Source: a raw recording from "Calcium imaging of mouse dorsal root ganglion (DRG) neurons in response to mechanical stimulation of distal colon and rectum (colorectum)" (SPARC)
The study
The authors image whole dorsal root ganglia (DRG, T12 to S1) still connected to the colorectum, ex vivo in warm Krebs solution, to map which neurons respond to mechanical stimuli (distension, mucosal shear) and to chemical stimuli applied to the colorectum.

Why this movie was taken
It is one of many recordings in a systematic survey, not chosen for what it shows. T12 ganglion, female mouse, 15.5 weeks, saline group. VGLUT2 sensory neurons express GCaMP6f (brighter when calcium rises). The stimulus, read from the file name, is fluid flow along the colorectal lining (20-30 ml/min in the record); onset times are not recorded. Only a small share of a ganglion's neurons serve the colon. Top: widefield fluorescence, reduced in size. Bottom: same field, aligned, showing each spot's rise over baseline relative to its surroundings (black none, white 5%), lightly smoothed in space and time, one contrast throughout. It hides field-wide changes; focus shifts, movement or debris can light it up, and rings or crescents during shifts are probably dust. 175 frames, one in 12 of 2100 kept, listed as 0 to 34.8 s, so brief events can be missed. The record's frame rate and pixel size do not fit this file; scale unknown.

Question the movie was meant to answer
Does calcium change in any neurons of this ganglion during the mucosal shear recording, and if so, where and when?

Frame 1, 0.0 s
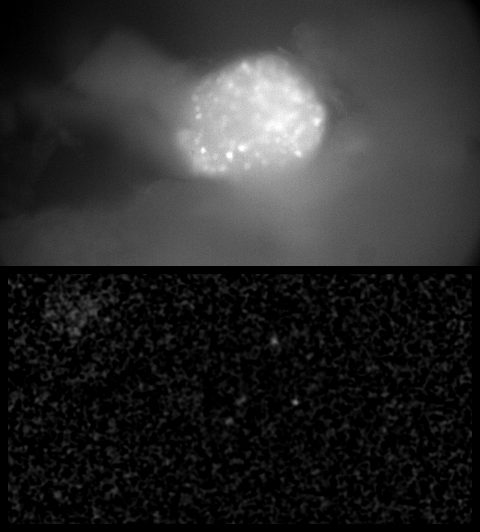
A dorsal root ganglion houses the cell bodies of sensory neurons, each with one axon branch to the periphery and another to the spinal cord. In this T12 ganglion only a small share supply the colorectum. Their endings in the gut wall convert mechanical force into action potentials. If these spikes reach the soma, voltage-gated calcium channels open and GCaMP6f in the VGLUT2 neurons brightens; pumps and buffers then clear the calcium over a longer time. Fluid flowing along the mucosa tests which cells sense shear, a stimulus that in other work recruits mainly endings close to the lining.

The ganglion now appears largely at rest. Many round somata glow within its capsule, several very brightly along the margin, but steady brightness mixes reporter expression, depth and resting calcium, so it does not identify active cells. Against baseline, only a few soma-sized spots within the ganglion are faintly raised, one toward the upper edge and others in the lower half. These could be slight spontaneous activity, the tail of an earlier transient, or movement of bright cells; one frame cannot decide. The diffuse patch outside the ganglion lies over dim tissue and is probably noise or drift rather than neuronal calcium. Whether flow has begun is unknown.

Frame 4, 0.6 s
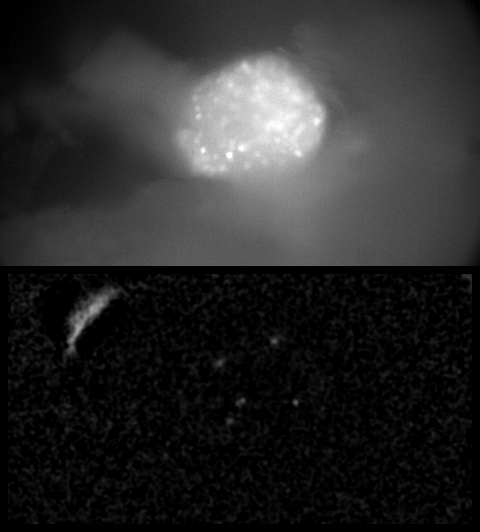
A neuron in the upper part of the ganglion, nearer its left margin, may be loading a little calcium. Its signal is absent at first and distinct by 0.4-0.6 s, as a few spikes opening its calcium channels would produce. The ganglion itself hardly shifts, so a bright cell sliding in place is an unlikely cause, but the spot is weak and rather broad, perhaps a soma below the focal plane.

Of the spots raised at the start, the lower-right one already fades, by roughly a quarter in 0.6 s. This suggests that pumps and buffers are clearing calcium left by firing before the recording began. The uppermost dips slightly and the others hold. Most neurons show no local rise, and nothing ties these few to shear.

The strongest change is not neuronal: the dim tissue beside the ganglion shifts its edge slightly, producing a growing crescent while the ganglion stays still. Bath flow or tissue tension could be moving it, so it does not mark stimulus onset.

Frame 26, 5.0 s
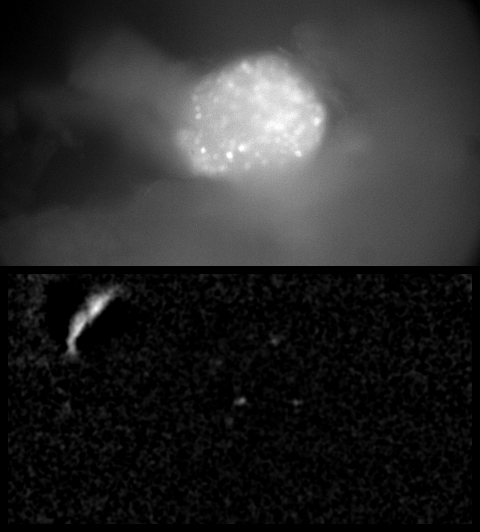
Two neurons change their calcium over these seconds. The lower-right soma loses its early signal by about 3 s, then brightens again from about 4.6 s and regains more than half of its starting level by 5.0 s. A lower central soma, raised since the start, climbs to about 1.7 times its earlier rise by 4.4 s and is just turning down. Clearance by pumps and buffers followed by fresh entry during renewed spiking would explain the first; an extra burst on top of existing calcium would explain the second. Both changes are small, a few percent at most.

The weak upper-left signal fades between 2.0 and 3.0 s, as a small load would when cleared, and begins to return near 5.0 s. The uppermost soma declines slowly.

The neighbouring tissue edge changes most at about 3.5 s, then partly relaxes. The ganglion does not move with it, so this displacement cannot account for the somatic signals. It may reflect flow or tension, but it cannot date the mucosal stimulus.

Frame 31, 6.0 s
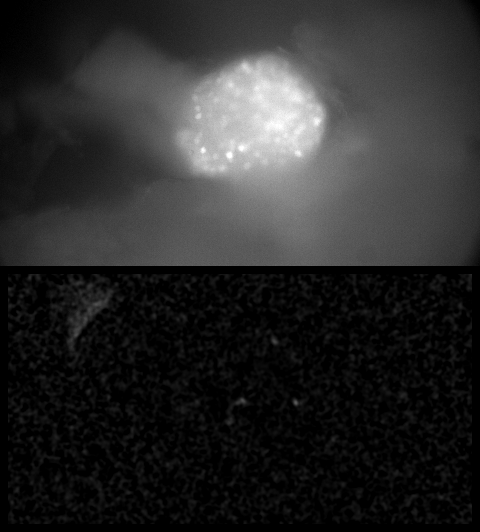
The lower-right neuron completes a small, quick calcium rise. Its soma keeps brightening to 5.4-5.6 s and then loses about a quarter of that signal by 6.0 s, without returning to baseline. A short spike burst that loads calcium and then slackens would do this, leaving pumps and buffers briefly ahead of entry.

The soma near the upper left margin flashes more briefly, peaking at 5.4 s and almost gone by 6.0 s. It is broad and weak, so a few spikes in a slightly out-of-focus cell are probable but not certain. The lower central soma weakens steadily to a thin arc by 6.0 s. Its signal looked two-lobed earlier, so two adjacent cells may be unloading at different rates.

The tissue beside the ganglion swings back and forth, with its edge weakest at 6.0 s. Pulsed flow or gut contractions pulling on attached tissue could cause this. The ganglion itself stays in place, so the swing does not explain these signals, and it does not date shear onset.

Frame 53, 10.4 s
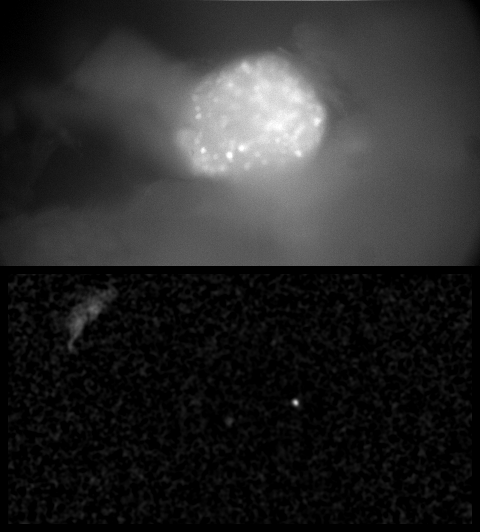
The lower-right neuron is now the clearest calcium response. From its partial dip at 6.0 s its soma brightens progressively through about 9.0 s and is still creeping up at 10.4 s, as a compact spot the size of a cell. The tissue beside the ganglion swings independently, peaking near 9.6-9.8 s, and the ganglion stays in place, so movement is not the cause. A climb over seconds suggests repeated spiking, with calcium entering faster than pumps and buffers remove it. The rise is only a few percent, perhaps diluted by out-of-focus light.

A second, compact soma in the left half of the ganglion flickers on for about a second around 8.4 s, as a few spikes would make it do.

The uppermost and lower central somata fade to near background by about 10 s, probably clearing earlier loads, while the faint soma near the lower margin persists. This is therefore no ganglion-wide activation. Few active cells would fit sparse colonic supply, but spontaneous firing is equally possible while shear onset is unknown.

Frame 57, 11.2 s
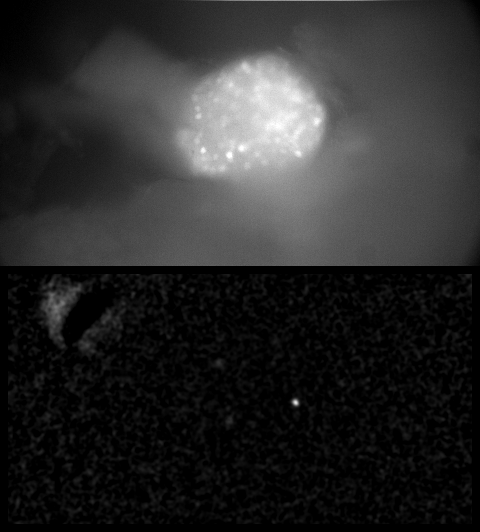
The lower-right neuron holds its calcium high and still edges upward, so entry through voltage-gated channels at least balances removal by pumps and buffers. Continued spiking probably maintains this, since slow clearance alone would let the signal sag.

The tissue outside the ganglion gives a useful test of movement. Its bright crescent breaks up at 10.8 s, and by 11.2 s a dark band with raised flanks has replaced it, as a displaced strip of tissue would produce. The ganglion stays in place and the neuron remains compact throughout, which rules movement out as its explanation. Flow or tension could cause the shift, but neither it nor the neuron's rise dates shear onset.

The broad soma in the upper left of the ganglion brightens faintly again from about 10.6 s, perhaps from a few spikes. The faint soma near the lower margin is still visible, but it is not the lower central one that faded; that cell stays at background.

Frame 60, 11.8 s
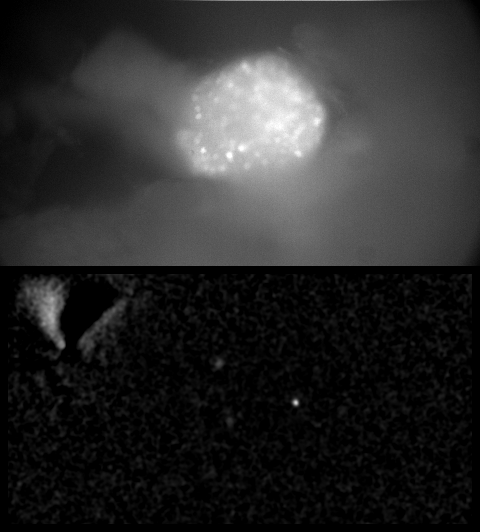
The lower-right neuron keeps its calcium high but may be passing its peak. Its signal holds to 11.4 s and then looks slightly smaller and dimmer, as it would if firing slowed and pumps began to outpace entry. The loss, about a tenth, is too small to call recovery. This soma is not among the brightest in the ganglion, so a bright cell edge sliding in place is a poor explanation for its compact signal.

The upper-left soma becomes clearer by 11.8 s while staying broad, about a second after it began to rise. A weak calcium load in a cell below the focal plane is probable. The tissue outside shifts further, its dark wedge widening between stronger flanks, but the ganglion does not move with it, so the shared timing need not mean a shared cause. The faint soma near the lower margin persists at one of the brightest cells, where residual calcium and slow brightness drift cannot be told apart.

The tissue shift may reflect flow or tension, without dating shear onset. Most neurons remain at rest.

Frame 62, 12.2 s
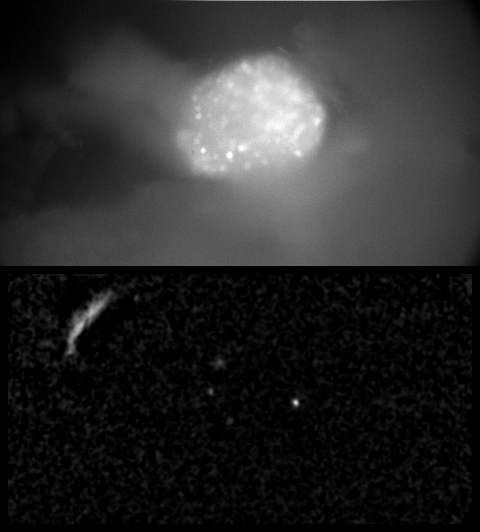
A neuron in the left half of the ganglion starts a calcium rise. Below the broad upper-left soma, a small compact spot is hardly visible at 11.8 s, faint at 12.0 s and clearer at 12.2 s. It lies where a soma flickered near 8.4 s, so this is probably a second short burst in the same cell, with a few spikes admitting calcium faster than it is removed.

The lower-right neuron stays raised, hovering just below its 11.4 s peak, so recovery has not clearly begun; continued spiking or slow clearance would both hold it there.

The tissue outside the ganglion swings back: its dark wedge collapses by 12.0 s and a single crescent returns by 12.2 s. The ganglion stays in place during the swing, so the new spot is unlikely to be produced by movement. The upper-left soma softens slightly but also outlasts this reversal, in favour of a real, weak calcium signal. Shear onset is still undated.

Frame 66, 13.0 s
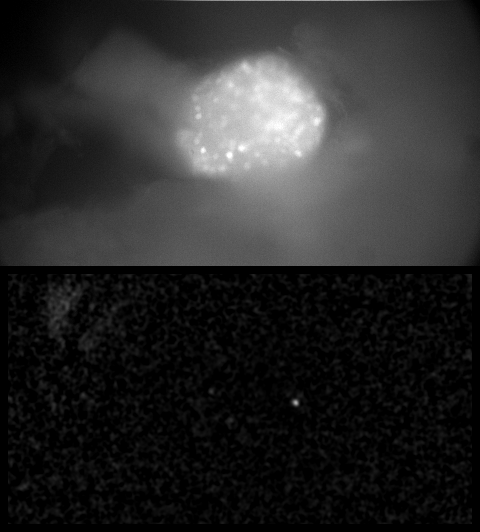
The lower-right neuron begins to recover. Its soma stays compact but loses about a fifth of its signal from 12.2 to 13.0 s, steadily and without shifting, so removal by pumps and buffers now exceeds entry. Its firing has probably slowed rather than stopped, because the fall is gentle.

The left-half neuron peaks at 12.4 s, then fades and is weak by 13.0 s. A few spikes could give such a transient lasting about a second, since GCaMP6f can follow a small load over that time. The broad upper-left soma weakens over the same period and is nearly lost by 13.0 s.

The crescent outside the ganglion also collapses to two faint patches. The shared timing could suggest movement, but the ganglion does not move with that tissue, and the two somata decline at different rates. Brief, small calcium loads are therefore the better explanation for both, although the link to shear remains open.

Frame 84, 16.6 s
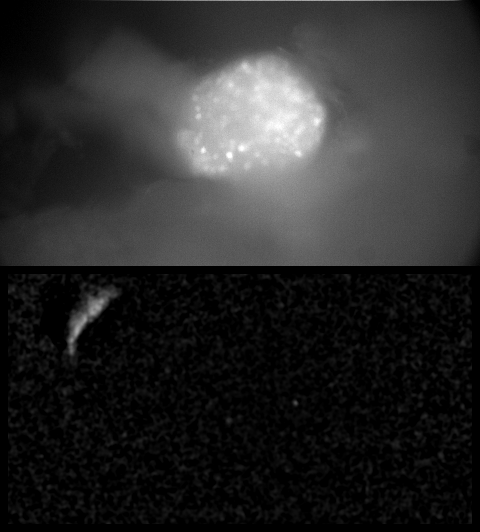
The lower-right neuron continues to recover, with removal by pumps and buffers exceeding calcium entry. Its soma is down to half its peak by about 14.4 s, levels off, rises slightly at 15.6-15.8 s and is faint by 16.6 s. That shoulder is probably a short renewal of spiking. GCaMP6f in lumbosacral ganglion somata can separate spikes at up to 4 Hz (PMC6513768), so a fall over several seconds probably reflects tapering spikes or slow somatic clearance rather than the indicator. With its climb and plateau this completes a transient of more than ten seconds, though its link to shear remains unproven.

The left-half neuron that flashed at 12.4 s shows another slight rise around 14-14.6 s. At 15.4-16.2 s a different soma, about two cell widths below it, gives one short transient and is near background by 16.6 s, as a brief spike burst would. The tissue outside swings strongly only afterwards, so it explains neither this flash nor the recovery.

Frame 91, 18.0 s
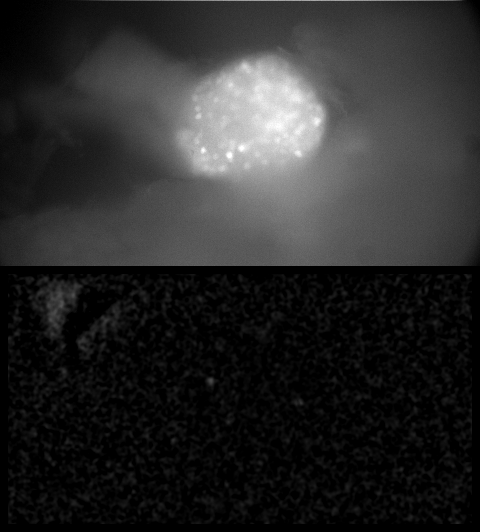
The lower-right neuron drifts back toward baseline, as pumps and buffers remove the last of its calcium. A residue persists to 18.0 s, now about a sixth of the peak. From about 17.4 s the spot broadens sideways because a second, weaker signal appears about one soma width from it; an adjacent neuron probably fires a few spikes as the first one empties.

A soma in the left half of the ganglion now brightens: absent at 17.2 s, faint at 17.6 s and a compact cell-sized spot by 18.0 s. It lies just above the cell that flashed at 12.4 s and is distinct from it. A few spikes could load it with calcium over this time. The tissue outside the ganglion moves strongly over the same period, its crescent peaking around 16.8-17.0 s and giving way to a dark wedge by 18.0 s. However, the ganglion stays in place, and movement of this kind would change a soma far less than seen here, so a calcium rise is the better reading. Shear onset is still unknown.

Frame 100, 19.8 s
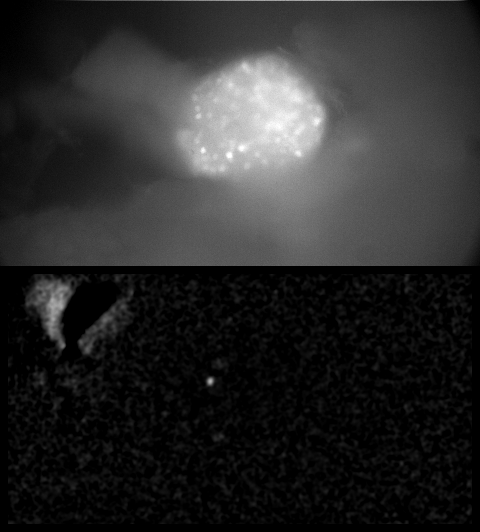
A neuron in the left half of the ganglion shows its strongest rise so far, in two steps. Its soma brightens to 18.4 s, loses about a third by 19.0 s, then climbs quickly to a compact, cell-sized peak by 19.6 s and holds at 19.8 s. Two spike bursts would do this, the second adding calcium before pumps and buffers had cleared the first.

The tissue outside the ganglion happens to follow a similar course, its flanks strong at 18.4 s, weaker by 19.2 s and strongest at 19.8 s. The ganglion does not shift with it: its own movement is only a few percent of a soma's width, far too little to brighten one cell this much. Either the coincidence is chance, or one mechanical disturbance moves the tissue and also excites this neuron's endings. The soma just below flickers weakly near 19 s, and a diffuse patch near the lower margin appears from 19.0 s, perhaps deeper cells.

The lower-right neuron is near baseline, so the two cells are not firing together.

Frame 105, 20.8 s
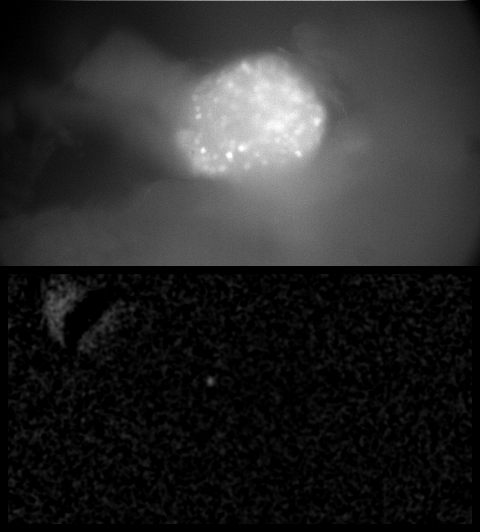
The neuron in the left half of the ganglion passes its peak and begins to recover, as expected if its spike burst has ended and pumps and buffers now remove calcium faster than it enters. Its soma stays bright to about 20.2 s, then dims steadily to roughly half by 20.8 s without changing position. A quick rise, short peak and smooth decline suit a brief burst read out by GCaMP6f. This fall is faster than the lower-right neuron's recovery, which took about three seconds to reach half, and would fit a smaller calcium load or a more abrupt end to firing.

The tissue outside relaxes over the same second, its flanks fading and its dark wedge narrowing, but the ganglion does not move with it, so the soma's decline is physiological rather than optical. The broad spot just above this soma and the diffuse patch near the lower margin also weaken; these faint signals remain doubtful. Nothing new appears in the lower right, and shear onset remains undated.

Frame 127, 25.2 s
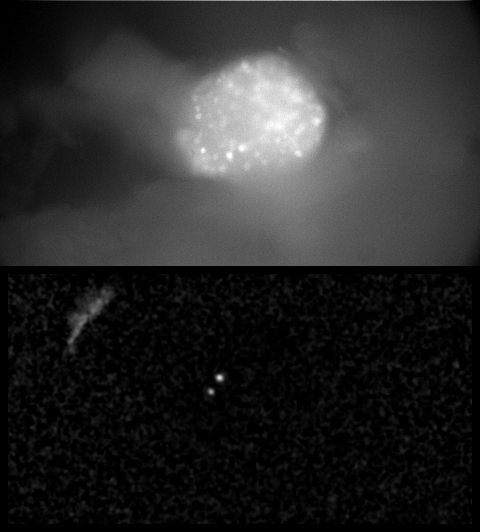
Two neighbouring neurons in the left half of the ganglion now show calcium rises, the upper one the strongest so far. Neither is detectable at 22.2 s, both begin by 22.4-22.6 s and both reach half of their early rise near 23.2 s. The upper cell peaks near the 5% display limit at about 23.8 s and has lost roughly 30% by 25.2 s, as after a spike burst followed by clearance. The lower rises less but keeps creeping up, so it probably keeps firing. It is the soma that flickered at 8.4, 12.4 and about 14.2 s.

They lie on either side of the soma active at 20 s, which is a separate cell, at baseline by 21.6 s and dark since. The ganglion stays in place while the tissue outside goes from wedge to crescent, so movement is not their cause.

Their near-simultaneous onset suggests shared drive, perhaps from the gut. Coupling through satellite glia is less likely, as none of 148 neurons was dye-coupled in three-month-old mice (PMC9916822), and coincidence remains possible. Shear onset is still unknown.

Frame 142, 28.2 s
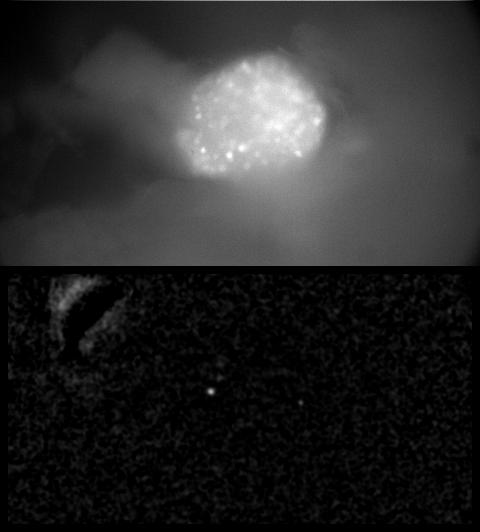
The two neighbouring neurons in the left half of the ganglion now part ways. The upper cell clears its calcium in stages: its soma dims sharply to 26.4 s, nearly doubles again by 27.2 s, then falls to a small fraction of its peak by 28.2 s. The rebound keeps the same position and is probably a second, smaller spike burst arriving before clearance was complete. The lower cell stays raised and even brightens a little, about five seconds after onset, so it probably keeps firing, although slower clearance could contribute.

The tissue outside passes from crescent to diffuse patch and back, then to a dark wedge, but the ganglion does not move with it, and these adjacent somata diverge. Movement therefore explains neither course. If a shared drive started them together, it did not hold them together.

A faint compact spot appears in the lower right from about 27.8 s. It lies about one soma width from the neuron active at 10 s, so it is probably an adjacent cell, perhaps the one that flickered near 18 s. Shear onset remains unknown.

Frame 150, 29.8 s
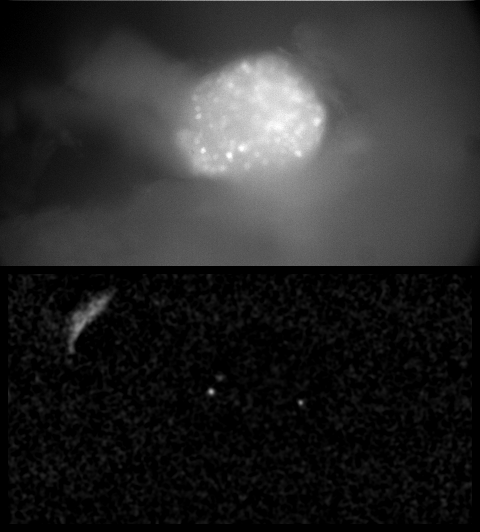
A second lower-right neuron is loading with calcium. The faint spot of 28.2 s strengthens through 29.2 s into a clear, compact soma by 29.6-29.8 s. It lies about one soma width from the cell active around 10 s, whose own position stays dark, so a neighbour is firing rather than the first cell for a second time. It persists while the tissue outside collapses from a dark wedge to a single crescent, and the ganglion does not shift, so movement is a poor explanation. A climb over about two seconds suggests repeated spikes.

In the left half of the ganglion, the lower neighbour holds its calcium nearly seven seconds after onset, through continued spiking or slow clearance. The upper neighbour rebounds again, more than doubling by 29.2 s, then fades. Together with its rebound near 27.2 s this looks like repeated short bursts, each adding calcium before the last is cleared.

Most neurons remain flat, and these three follow separate time courses. Shear onset is still unknown.

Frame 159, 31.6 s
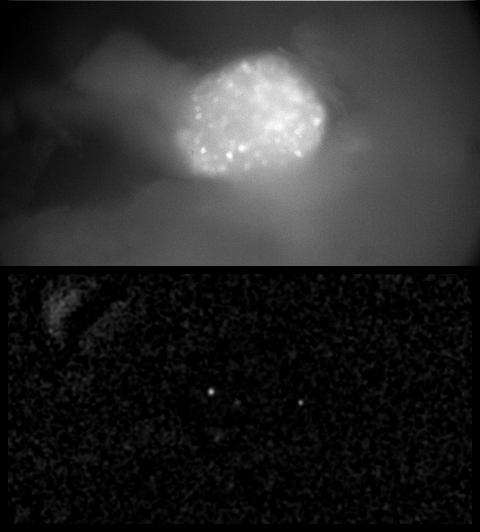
The lower cell of the left-hand pair keeps its calcium high almost nine seconds after onset. Its soma stays compact and nearly constant while the tissue outside fades, forms a strong crescent again at 30.8 s and splits around a dark wedge by 31.6 s, so movement is a poor explanation. So flat a plateau probably needs continued spiking, because slow clearance alone should produce a decline. Its upper neighbour returns close to baseline by about 31 s, with no further rebound.

The second lower-right neuron remains raised but stops growing, and dips a little near 31.0 s. Its rise levels off below that of the cell beside it at 10 s, as weaker firing balanced by calcium removal would make it do.

A faint spot to the right of the lower cell, present from about 30.4 s, persists just above the noise. It sits at the lower central pair of somata that were raised in the first seconds, so a small new calcium load is plausible. A diffuse patch near the lower margin is too broad to assign to one neuron. Shear onset is still undated.

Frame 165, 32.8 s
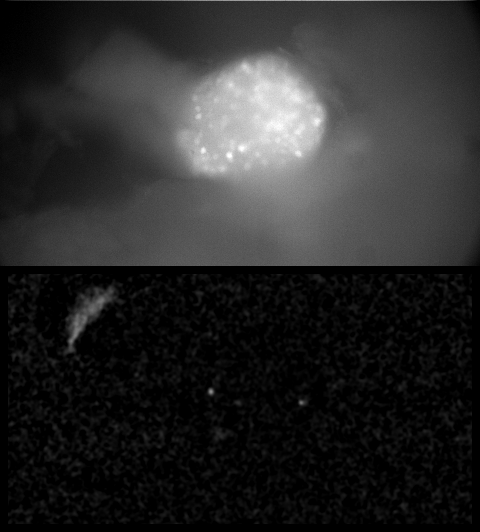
The lower cell of the left-hand pair now seems to be leaving its plateau, roughly nine to ten seconds after onset. Its compact soma holds to about 32.0 s, then dims gradually by 32.8 s, as expected if firing slows and pumps and buffers begin to outpace calcium entry. The tissue outside jumps from its wedge to a single crescent by 32.0 s and largely keeps that form, whereas the soma declines smoothly afterwards, so the jump alone is a poor explanation. The loss is still partial, and renewed spiking could reverse it.

The second lower-right neuron stays modestly raised, probably still firing weakly. By 32.8 s its signal spreads to the side away from the first cell. The ganglion has not shifted, so a third adjacent soma starting a weak rise is more likely than displacement.

The faint spot near the lower central somata persists. The patch near the lower margin also continues, but it remains too diffuse to call a neuron. Shear onset is still undated.

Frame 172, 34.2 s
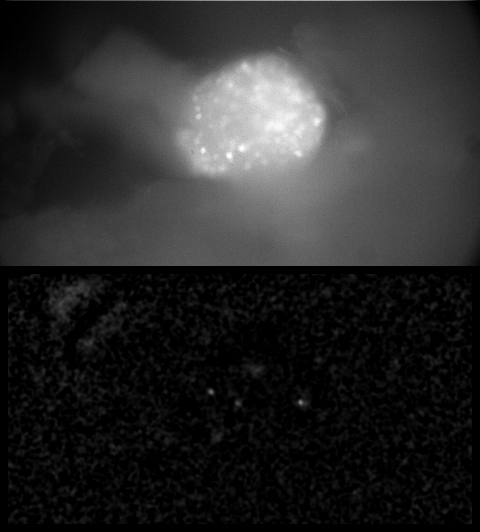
The left-hand pair's lower cell is unloading its calcium slowly but steadily. Its soma loses about a quarter of its remaining signal from 33.0 to 34.2 s, about eleven seconds after onset. A decline this shallow suggests that firing is tapering rather than stopping abruptly, although slow somatic clearance could look the same.

The second lower-right neuron holds its plateau with only small fluctuations, so weak spiking probably still balances removal. The side signal noted at 32.8 s persists beside it, as a third, weakly active soma would.

The faint spot to the right of the left-hand cell dips near 33.2 s and regains its earlier strength by 34.2 s as a soma-sized signal, making a small calcium load in another neuron more plausible. The tissue outside collapses from crescent to diffuse patch and then splits around a wedge, but the ganglion does not move with it. A broader haze in the middle of the ganglion appears from about 34.0 s and is more likely out-of-focus light, perhaps from deeper cells, than one neuron. Shear onset remains undated.

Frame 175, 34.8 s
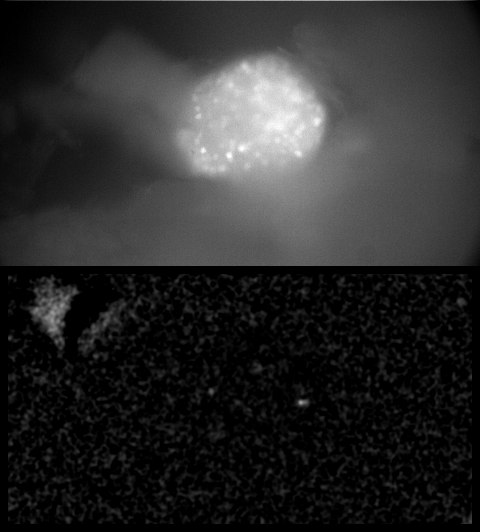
The recording ends with the second lower-right neuron still loaded with calcium and the left-hand pair's lower cell only about half recovered. The left cell dims from 34.2 to 34.6 s and then holds, about twelve seconds after onset, as expected if firing has tapered while pumps and buffers remove the remainder. The lower-right soma brightens further, and its elongation at the end comes from the adjacent third spot, which strengthens too; renewed spiking in two neighbours is probable, though the last frames are noisier. The tissue outside opens into a wide wedge with strong flanks, without moving the ganglion.

The spot to the right of the left-hand cell smears but is still faintly present, and the central haze persists, probably as out-of-focus light.

Overall, the convincing calcium rises are in two adjacent lower-right neurons in turn, the left-hand pair and the cell active near 20 s; the briefer flickers are less certain. Their staggered timing fits either sparse gut input or spontaneous firing; without shear onset, this recording cannot separate them.

